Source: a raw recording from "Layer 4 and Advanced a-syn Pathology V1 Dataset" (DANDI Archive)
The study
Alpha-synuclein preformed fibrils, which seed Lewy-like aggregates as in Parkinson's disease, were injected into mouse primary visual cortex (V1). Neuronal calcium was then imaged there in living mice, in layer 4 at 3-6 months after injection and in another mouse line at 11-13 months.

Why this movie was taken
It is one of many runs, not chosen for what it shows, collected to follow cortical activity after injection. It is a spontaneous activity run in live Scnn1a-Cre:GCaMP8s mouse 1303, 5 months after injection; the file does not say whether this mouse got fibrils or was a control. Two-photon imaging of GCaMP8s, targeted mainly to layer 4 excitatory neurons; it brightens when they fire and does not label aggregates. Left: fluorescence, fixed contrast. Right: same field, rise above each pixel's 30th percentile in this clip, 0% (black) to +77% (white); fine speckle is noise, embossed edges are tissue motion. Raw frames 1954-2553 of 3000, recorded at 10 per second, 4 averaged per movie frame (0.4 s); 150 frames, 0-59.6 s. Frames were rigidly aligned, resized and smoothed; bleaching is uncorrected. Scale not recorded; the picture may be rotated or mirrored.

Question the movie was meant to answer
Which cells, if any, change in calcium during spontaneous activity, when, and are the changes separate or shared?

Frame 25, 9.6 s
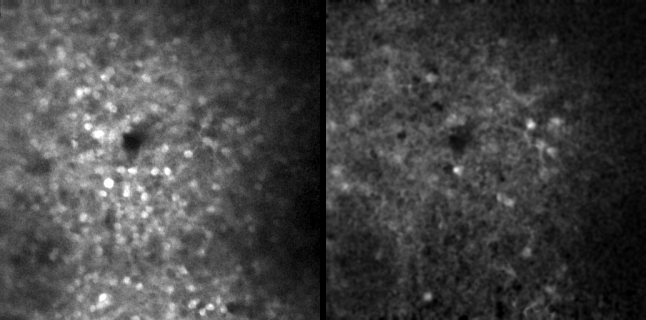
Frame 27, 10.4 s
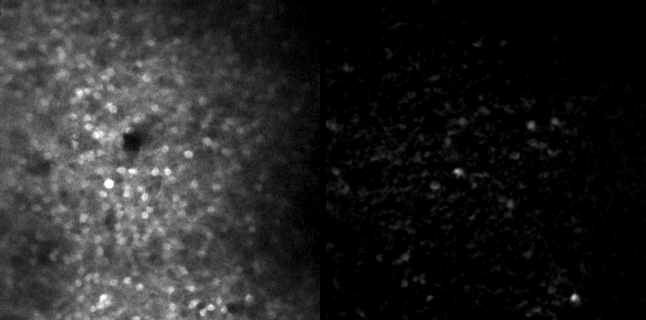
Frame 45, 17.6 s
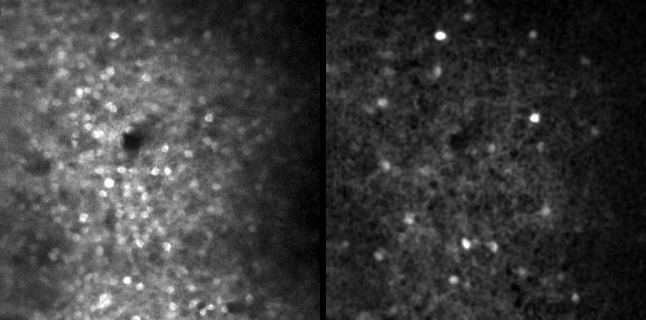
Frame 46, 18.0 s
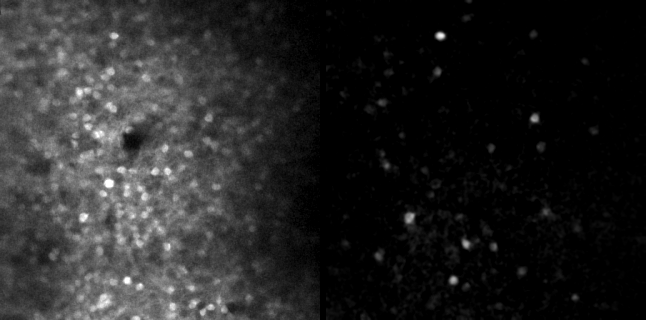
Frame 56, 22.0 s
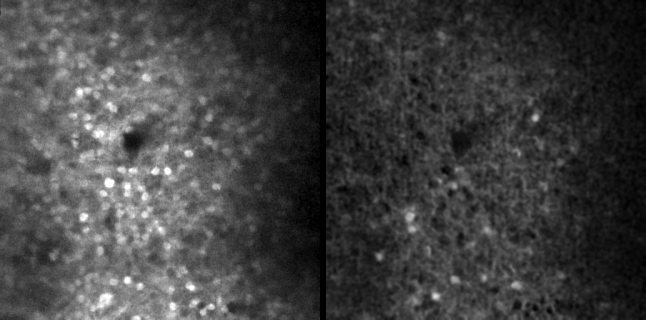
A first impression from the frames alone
A set of cells active early in the clip seems to return together at the end after a long absence. In the displayed frames, three somata are raised together at 4.8 and 6.8 s, with the diffuse spot, and the three somata again from 17.6 to 22.8 s. They are mostly absent as a group from about 30 to 57 s. At 59.6 s all four sites stand out again, with almost no haze. Firing bouts are individually timed, so the same combination recurring could mean a recurrent layer 4 assembly or a returning brain state; that is inference. The main rival is slow axial drift carrying the plane away from these cells and back. I matched the sites by eye on selected frames, so chance remains a real possibility. The notes describe these cells singly and do not link the two periods.

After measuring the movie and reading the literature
Same few neurons return together after long silence
In one minute-long recording from one mouse's visual cortex, five nerve cells that were active in the first 24 seconds went nearly quiet for about half a minute and rose together again in the last two seconds, a match unlikely for unrelated cells but seen only once and with its cause untested.

First the limits. There is one return, in 1 of 6 movies, in the last four frames. The same cells could not be found in either of the mouse's two other runs, no depth stack or behaviour record exists, and a return of the whole population pattern was tested and not found.

What is seen: the four sites chosen by eye, and a fifth, are active in the first 24 s, fade, stay under 4 sigma from about 35.6 to 53.6 s, and rise together from 58.4 s. The silence has exceptions at 27, 34 and 54 s. At fixed thresholds 5 of 11 strongly early-preferring cells return and 6 do not; 5 of 9 cells rising at the end belong to the early group. My first ranking matched 5 of 5, but that was the best of the choices: across 150 analysis variants the usual overlap is 3 of 5. Averaged over variants it still exceeds every one of 23303 sets of independently shifted traces, and all 139 shifts of the whole population that keep its synchrony. The weaker threshold count does occur by shift, in 139 of 23303 and 7 of 139 cases.

Could handling of the data have made it? My traces come from the left panel, so the display baseline does not enter. Averaging four frames blurs timing to 0.4 s, enough to hide the firing order but not to choose the same cells half a minute apart. The 60 s excerpt matters more: it cuts the event short and is the only reason there is just one return. Rigid alignment leaves residual shifts up to 0.5 px, with no step at the return. A single plane cannot exclude tilt: lower-field texture outside the cells also goes back toward its early pattern. Against tilt, three of five cells decay at once, four of five stay visible in the gap, and 15 stable lower cells do not change.

Meaning: shared activity of a subset is probable (0.75). Coupling, common input and arousal are untested, and alpha-synuclein cannot be invoked because the injection is unknown. Recurring spontaneous ensembles in mouse visual cortex are known, as is slow arousal-linked co-variation. What remains is a single layer 4-targeted example. The full raw run with shifted controls would decide it.

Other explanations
1. Common input or arousal acting on a subset. For: slow co-variation. Against a field-wide state: 6 of 11 early cells do not return, global brightness correlates -0.06 to 0.2. Not separable from an assembly; both sit inside the 0.75.
2. Axial or tilt motion. For: lower-field texture return; focus disturbance at frames 91-99 close to the last activity; the fifth site vanishes in the gap. Against: fast decay in 3 of 5, visible somata in 4 of 5, unchanged stable cells. About 0.10, no depth stack to settle it.
3. Chance and selection after viewing. Against: 0 of 23303, 0 of 8849 with window search. For: n = 1 return, observed in the last four frames; exact 5-of-5 only in 2 of 150 variants; one of about 1730 surrogates in another movie did reach 5 of 5. About 0.13.
4. Neuropil, haze or display scaling: 0 of 5 sites explained by surround. About 0.02.
5. Fibril pathology: untestable, group unknown.
6. Swap with cells active in the gap: of eight most anticorrelated cells, two were already low by frames 141-145, and of five checked frame by frame the clearest, (133,170), fades gradually from about frame 139 (39 to -6%). A sharp swap is not supported.

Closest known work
Nearest, opened (passages): PMC8376248, ensembles in spontaneous activity of awake mouse visual cortex, with stable ones 54% of day-1 spontaneous ensembles. Same: V1 sets recurring without a stimulus. Differs: layer 2/3, tracked over days in 5 min sessions. What is left as new: only one example, in a layer 4-targeted mouse of unknown injection status.
PMC6458908 (opened, passages): slow firing changes largely tied to arousal, with some neurons opposed to the population. Differs: electrodes, mainly prefrontal cortex.
PMC8643497 (opened, passages): cortical fibril pathology raises spontaneous activity and whisking-linked correlation, but not stationary correlation. Differs: somatosensory layer 2/3, striatal injection.
PMC13648356 (opened, passages): layer 4 and layer 2/3 activity in V1 predict each other without stimulus. Differs: no small recurring sets in passages read.
PMC5030095 (not opened, abstract): locomotion effects in V1 layers 2/3 and 4.

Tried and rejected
Whole-population return: best distant match is frames 1-15 with 76-90, p=0.065. Template from frames 1-30 gives 0.15-0.23 at the end and up to 0.25 in the gap.
Any shorter early set: for 25-frame sets, 296 set/window pairs give at most 3 of 5, in 4 pairs, all at starts 146-147.
Early set against every later jump: 0 or 1 of 5 at start frames 67-143, then 3, 3, 4, 5 at 144-147; the windows at 144-147 overlap one event.
Lower field only (84 cells): 5 of 5; 0 of 5000 shifted sets reach it, 6 reach 4, so location alone does not explain it.
Time-reversed scan: 1 of 5.
Masked block correlation: too saturated (0.97-1.00) to judge focus. Fits for A, B and the fifth are pulled by neighbours or hit limits, so their widths are not used.
Dropped from the first version: that cells active in the gap switch off as the five return, and that exact 5-of-5 is the general result.

